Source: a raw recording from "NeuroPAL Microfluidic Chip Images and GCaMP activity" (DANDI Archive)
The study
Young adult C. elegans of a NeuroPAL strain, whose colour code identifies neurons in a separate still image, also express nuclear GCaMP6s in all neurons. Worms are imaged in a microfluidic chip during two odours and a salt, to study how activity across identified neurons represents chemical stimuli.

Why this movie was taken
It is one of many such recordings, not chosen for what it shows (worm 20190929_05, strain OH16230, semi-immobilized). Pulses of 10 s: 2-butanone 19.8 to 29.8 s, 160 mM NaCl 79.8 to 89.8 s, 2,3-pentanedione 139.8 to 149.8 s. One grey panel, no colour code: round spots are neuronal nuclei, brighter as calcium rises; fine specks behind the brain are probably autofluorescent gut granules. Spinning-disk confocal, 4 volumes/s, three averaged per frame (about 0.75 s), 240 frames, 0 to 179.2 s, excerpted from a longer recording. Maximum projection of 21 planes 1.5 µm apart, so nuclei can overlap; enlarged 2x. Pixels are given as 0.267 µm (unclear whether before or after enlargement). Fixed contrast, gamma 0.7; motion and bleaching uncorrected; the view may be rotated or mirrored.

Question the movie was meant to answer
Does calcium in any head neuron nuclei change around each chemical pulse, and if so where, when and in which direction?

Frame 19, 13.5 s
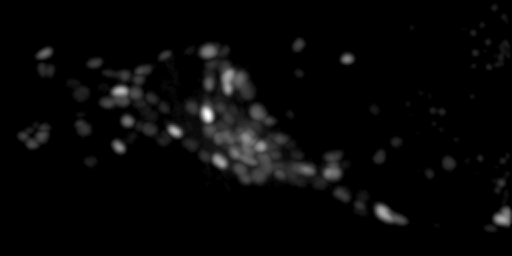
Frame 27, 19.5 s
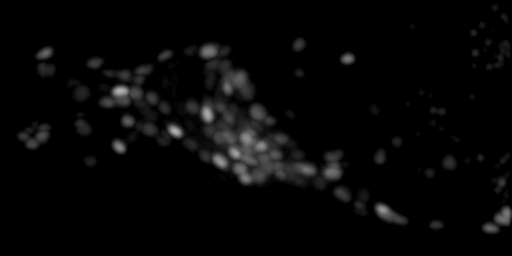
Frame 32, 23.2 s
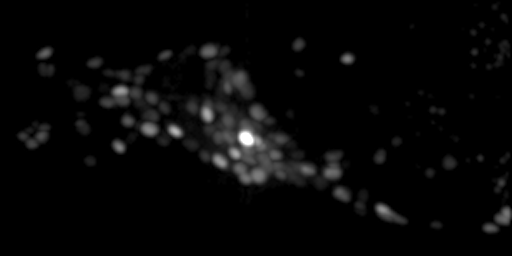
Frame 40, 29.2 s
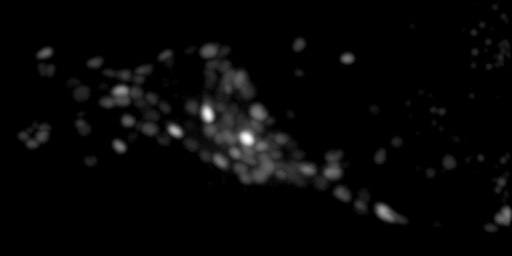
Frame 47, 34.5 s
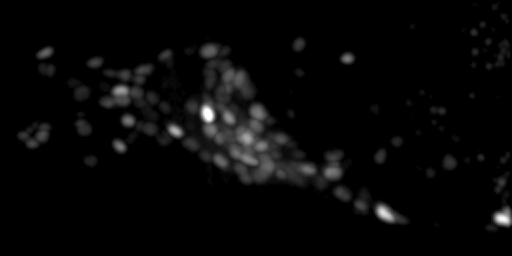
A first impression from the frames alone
Each main dorsal burst comes just before or with a fall of the elongated cell, as if it were a state-exit signal. The six dorsal episodes in the notes (about 7 to 15, 44, 63 to 66, 78 to 83, 109 and 134 s) each sit beside a loss of elongated-cell calcium: the fall from 12 s, a roughly 15% dip at 44 s, the fast drop at 61 to 66 s, the collapse at 82.5 s, the decline from 112.5 s and the fall from 132 s. At 44 s the elongated cell and the edge-of-view ventral cell dipped and then recovered, which looks like an aborted exit. The notes argued against simple opposition because these cells can be high together. A transition signal that starts while the state is still high would explain that overlap. Slow indicator kinetics and post hoc pairing weaken the idea, and a faint dorsal rise near 167 to 169 s occurs while the elongated cell is rising.

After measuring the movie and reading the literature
Bursting head cells, with exit role unproven
In one worm, a pair of nerve nuclei burst mostly while one slow brain state is on, and four of four switches out of that state fell within a burst, but three of seven bursts led to no switch and the link was not clearly beyond chance and did not repeat in the one other worm tested.

What came out against the claim comes first. An exit signal should start before the state falls. Burst onsets do not predict falls better than random times within the high state (p=0.50 and 0.19 for two onset definitions). A similar state-gated cell in another worm shows no link to exits beyond chance. Causal tests cannot be run on a recording.

The bursts themselves are real. Two dorsal nuclei fire as one (r=0.97), seven times, and drift and reference nuclei do not explain it. They burst more often when the elongated cell's state is on (duty 0.39) than when the opposed group is strongly active (0.11). I infer that this state is the backward command and the elongated cell AVA-like (about 70%), from position and partners across movies.

What survives is coincidence. The five fastest falls of the unclipped partner cell lie 0 to 3.8 s after a burst peak. Four of four switches to the opposed group lie inside a burst at four of six thresholds, but bursts fill 38 to 41% of the state, and the shift test runs from p=0.013 to 0.41 with threshold. The peak test is strong against whole-movie shifts (0 of 224), weak within the state (p=0.09 at 6 s), and leans on the salt-time event (p=0.058 without it). At 63 s the switch begins before the burst peaks. Three of seven bursts have no exit, and two slower falls have no burst.

The 44 s dip is present in three state cells and recovers partly in two. As an aborted exit it is one event, and I give it 8%.

Data handling: averaging to 0.75 s and slow nuclear GCaMP make leads of 0 to 0.8 s unreadable, so order at three of the five fastest falls cannot be decided. Maximum projection could mix nuclei at different depths and turn focus change into brightness; it is unlikely to make opposite-signed signals tens of pixels apart, but raw volumes were not available. Display clipping flattens the elongated cell's plateau, hence the partner. The excerpt, cut from a longer recording, limits us to four exits and could make the alignment look better or worse.

Nearest published result: Kaplan and colleagues found SMD peaks at the end of reversal commands in immobilized worms, with longer reversals when SMD is silenced. Our cells may be SMD or a related head-steering class, but SMD is less active in reversal, and no identity is shown. Little is left as new. Identifying the pair in the NeuroPAL still image and scoring all worms would decide it.

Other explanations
1. An exit-promoting or exit-accompanying burst of SMD kind, about 30%. For: 4 of 4 exits in a burst, 5 of 5 fastest falls, and published SMD peaks at the end of reversal commands in immobilized worms. Against: onset null in the high state; at 63 s the switch begins before the peak; threshold dependence; failed in rec_16006552; SMD is reported less active in reversal, whereas these bursts favour the putative reversal state.
2. Chance and post hoc pairing of the exit link (included in the 50% above). For: duty 0.38 alone gives 4 of 4 in about 2% of independent draws, but about 30 cells were screenable and the pair was chosen on the same data.
3. Elongated cell marks the forward state, bursts being forward head bends, about 15%. For: SMD rhythms are nested in forward states. Against: anatomy of partners and opposed cells.
4. Salt as common cause: applies to 1 of 4 exits (82 s); that burst's half-rise was about 77 s, before salt at 79.8 s. The peak test leans on this event.
5. Motion, focus, clipping, overlap, about 5%. Drift small, reference nuclei flat, partner unclipped; depth not testable in a projection.

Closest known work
Nearest: PMC7014571 (Kaplan 2020, opened). Same: in immobilized worms SMDD/SMDV peaks coincide with reversal-command termination; silencing SMD lengthens reversal states; fast rhythms nest in slow states. Different: identified cells, less active in reversal. Left as new here: at most bursts without exit and one partial dip, in unidentified cells of one worm.
PMC13661047 (opened, passages): NeuroPAL-GCaMP6s worms in a chip, AVA, RME, SMDD and SMDV clusters; passages read do not time SMD bursts to AVA falls.
PMC13246447 (opened, passages): ordered head-steering activity through reversal and turn in moving worms (SAA, RMD, then SMD, RIV).
PMC8570696 (search abstract only): RIM sets reversal and run length.

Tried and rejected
Lead by onset: not beyond chance in the high state. My first claim of within-state p=0.007 as robust: threshold dependent, withdrawn. 'Near silent in the opposed state': only partial, duty 0.11, and dorsal signal reaches 0.465 there. Elongated cell as sole readout: clipped, replaced by its partner. Lower dorsal nucleus: r=0.58, separate. Screen for a homologue in other worms: none consistent. Silencing or activation, colour-based identity and the whole raw recording: not available here.

